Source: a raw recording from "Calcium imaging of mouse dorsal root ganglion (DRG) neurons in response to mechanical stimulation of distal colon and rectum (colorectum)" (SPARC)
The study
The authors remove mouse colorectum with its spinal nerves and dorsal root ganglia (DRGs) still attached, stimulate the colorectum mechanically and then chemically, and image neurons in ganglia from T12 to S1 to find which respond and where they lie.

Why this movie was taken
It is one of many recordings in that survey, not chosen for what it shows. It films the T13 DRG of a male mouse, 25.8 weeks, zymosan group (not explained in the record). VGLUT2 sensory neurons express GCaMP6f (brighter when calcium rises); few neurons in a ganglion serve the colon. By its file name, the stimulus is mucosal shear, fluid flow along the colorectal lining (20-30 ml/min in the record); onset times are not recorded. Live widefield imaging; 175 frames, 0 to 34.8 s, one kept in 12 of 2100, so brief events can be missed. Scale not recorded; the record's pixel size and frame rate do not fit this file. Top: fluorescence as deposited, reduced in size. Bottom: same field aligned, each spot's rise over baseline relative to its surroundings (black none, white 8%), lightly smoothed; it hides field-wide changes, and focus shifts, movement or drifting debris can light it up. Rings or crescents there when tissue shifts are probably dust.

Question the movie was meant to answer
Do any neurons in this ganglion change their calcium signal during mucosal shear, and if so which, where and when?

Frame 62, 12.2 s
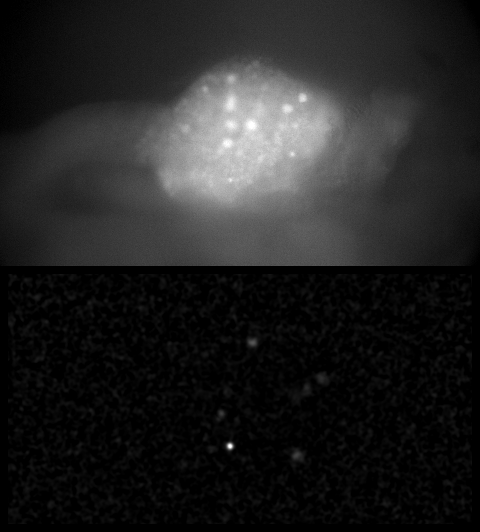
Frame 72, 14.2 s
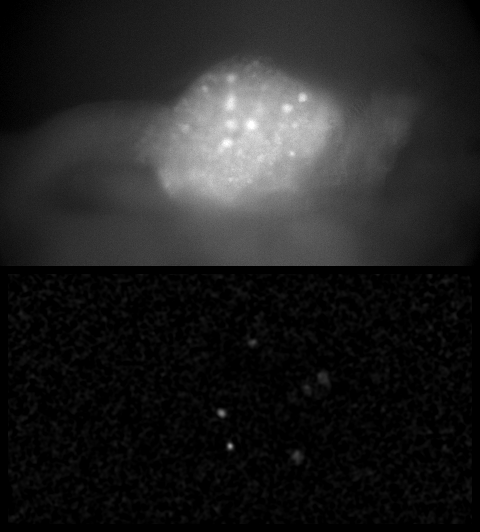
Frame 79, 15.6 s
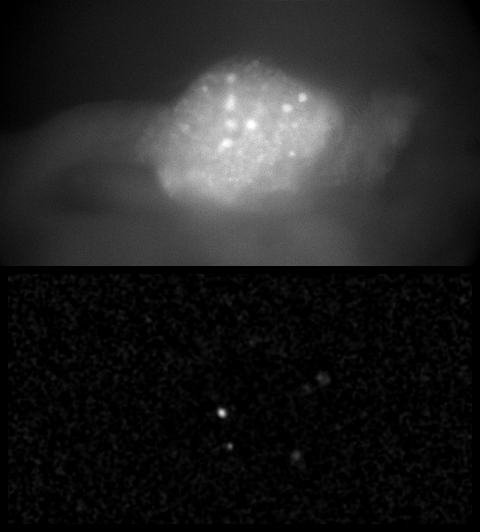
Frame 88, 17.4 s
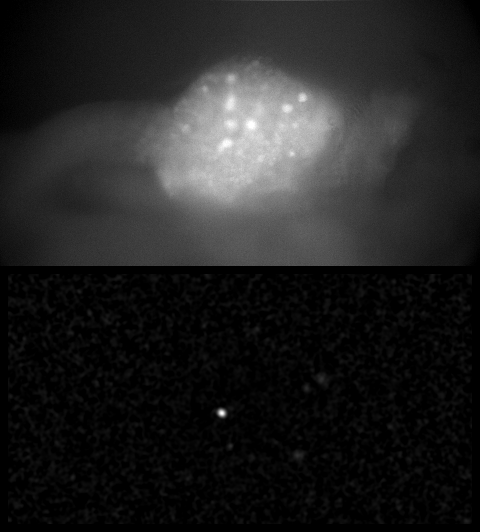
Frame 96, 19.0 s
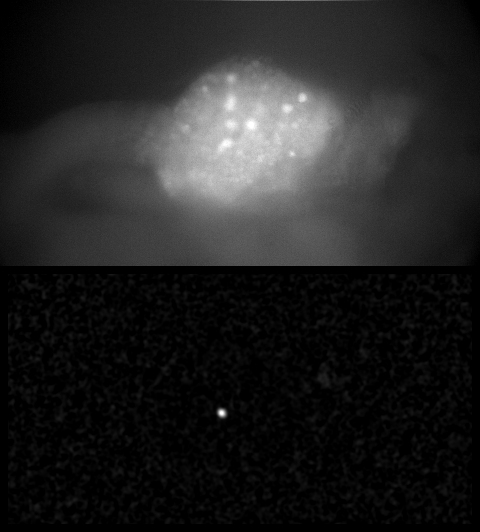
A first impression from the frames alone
One neuron switches on in mid-recording and holds its calcium high, with almost no decay, to the end. Seen in frames: the site is dark at 9.8 s, compact and fixed from about 11.4 s, near the map ceiling by 17.4 s and still there at 34.8 s, and a matching lobe appears in the raw image. The notes measure a plateau of 12-14% over rest. Established: DRG GCaMP6f transients usually fade within 1-2 s of a spike, and colonic mucosal afferents mostly fire brief bursts. Inference: the hold of more than 14 s could be tonic firing of a slowly adapting or zymosan-sensitised afferent, spontaneous or ectopic discharge, or a calcium load that is not cleared (mitochondrial release, an injured cell). A quiet, dim neuron that becomes one of the most active sites beside an unchanging bright soma is the strongest event in the movie.

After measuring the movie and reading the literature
A sensory neuron switches on and stays on
In one recording, one quiet sensory neuron in a mouse ganglion brightened within a few seconds and stayed bright to the end, including about 6 s after the tissue vibration that we take to mark fluid flow through the colon had stopped; whether it was still firing or only holding calcium was not tested.

Firing was not shown. The full-rate file, a later recording of this cell or a firing block is needed, and the one indirect test, ripple on the plateau, was negative. What is shown is one event in one cell of one movie.

A neuron-sized spot in the T13 ganglion, quiet for 11.5 s, rose by 2.3-2.8 % at 11.8 s, partly relaxed within about a second, climbed in steps from 13.4 s and held near 12 % from 19 s to the end. Noise is 0.35 %. A shift of 0.3 px would give at most 0.4 % and defocus at most 0.2 %, so the raw movie, not alignment or the rise map, contains the change: the spot is plain in deposited frames. Keeping one frame in 12 cannot create a plateau of 80 consecutive kept frames, but it hides individual spikes, and reduction to about 8 px per cell may blend neighbours.

Valve times are missing. Tissue jitter grows at about 4-6 s and ends at about 28 s in both shear movies of this ganglion; I infer that flow ran between. On that clock the cell began 6-7 s into flow and ignored its end: 12.0 % before, 11.6 % at the close, with any decay slower than about 100 s. If its drive had stopped at 28 s, clearance at 1.7-4.1 s would have left 0.8-3.8 %.

Two readings remain. Sustained discharge independent of continued flow is favoured, at 55 %, because the first small event cleared and build-up was stepwise, and because spikes above 4 Hz fuse into a raised level in this preparation. Held calcium without spikes is close behind at 33 %, because the plateau is smoother than simulated irregular firing (SD 0.43-0.46 % against 0.8-4.1 %) and requires regular, small spikes or saturation. A slowly adapting flow response is about 8 %: late, unaffected by flow end, and unlike brief mucosal bursts.

The cell shows no plateau in 0 of 3 other movies of its ganglion, that is, it never repeats. A fixed rule finds a held rise in 1 of 5 other movies, the other shear movie of this ganglion, and in 0 of 2 saline movies; the rule is weakened by movement in the distension files. Nothing can be said about zymosan, nor whether this cell serves the colon.

The nearest work opened, PMC6513768, shows fused signals during electrical stimulation; PMC11017743 shows spontaneous DRG activity. Only the single example is new. Its use is a caution: scoring 'rose during shear' would call this neuron a responder.

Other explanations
1. Calcium load not cleared / non-spiking elevation (mitochondrial or store release, stressed or injured cell), about 33 %. For: smooth plateau, no measurable decay (time constant above 100 s). Against: the first small event partly decayed; 2 of 2 other strongly active cells measured fall with tau 3.0 and 4.1 s - but clearance may fail only at high load, so this does not exclude it.
2. Shear-evoked slowly adapting response, about 8 %. For: starts inside the presumed flow. Against: 6-7 s delay, no fall at 28 s, no distension response in Lyr2_2; shear spikes are usually below 2 Hz here, mucosal afferents are silent with brief bursts. The clock is inferred from jitter.
3. Movement, focus, debris, soma edge, display, about 2 %. Against: synthetic shift and defocus tests, fixed compact centroid, steady neighbour.
4. Zymosan-sensitised firing: cannot be tested with one animal and one event. The fixed rule found 1 held cell in each of 2 zymosan-group shear movies from the same ganglion and 0 in 2 saline movies; this is one ganglion, so it is no evidence of a group difference.

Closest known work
Nearest: PMC6513768 (opened at passages), same group and a like preparation, lumbosacral: electrode plus GCaMP6f show fused elevation at 4-8 Hz. Same: a raised signal as proxy of firing. Differs: electrically driven, ends with the drive. PMC7991386 (opened): source paper, same calibration for T12-S1; no firing outlasting shear in what was read. PMC11017743 (opened at passages): spontaneously active L4 DRG neurons in vivo with GCaMP6s in inflammatory pain, silenced by lidocaine. Same: ongoing activity imaged in DRG somata; differs: limb inflammation, nerve block proves firing. PMC6288476 (opened at passages): mucosal afferents silent at rest, brief bursts. PMC5117853 (opened at passages): skin, not a match. PMC12140901 (abstract only): clustered spontaneous firing after nerve injury. Left as new: only a single example in a colon-attached T13 ganglion, with the onset caught and no fall at presumed flow end.

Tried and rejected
Lyr1 and Lyr2 as simultaneous planes: rejected. Fast intensity changes are uncorrelated at lags -5 to 5 (-0.20 to 0.16), the distension steps differ by about 1 s, and the cell at 272,71 is active at different times; the high shift correlation of the distension pair (0.75-0.79) reflects the shared protocol. Spots 219,151 (Lyr2_2) and 218,148 (Lyr1_3-S) as the same cell: centroids lie 5.8 and 3.7 px away, so probably neighbours, though the second is within half a cell width and other focus, and is not firmly excluded. Ripple on the plateau: none (0.354 vs 0.350 %); the same measure found fluctuation in a flickering cell, 257,136 in Lyr2_2 (0.779 vs 0.318 %). Counter-control: other flat elevations (297,189 in Lyr2_2; 218,177 in Lyr1_3-S) are also ripple-free, and the 249,123 control in Lyr1_2 is movement-locked and was dropped. My earlier statement that sustained rises occur in 3 of 5 other movies, including saline, was by eye; the fixed rule gives 1 of 5 and it has been narrowed.

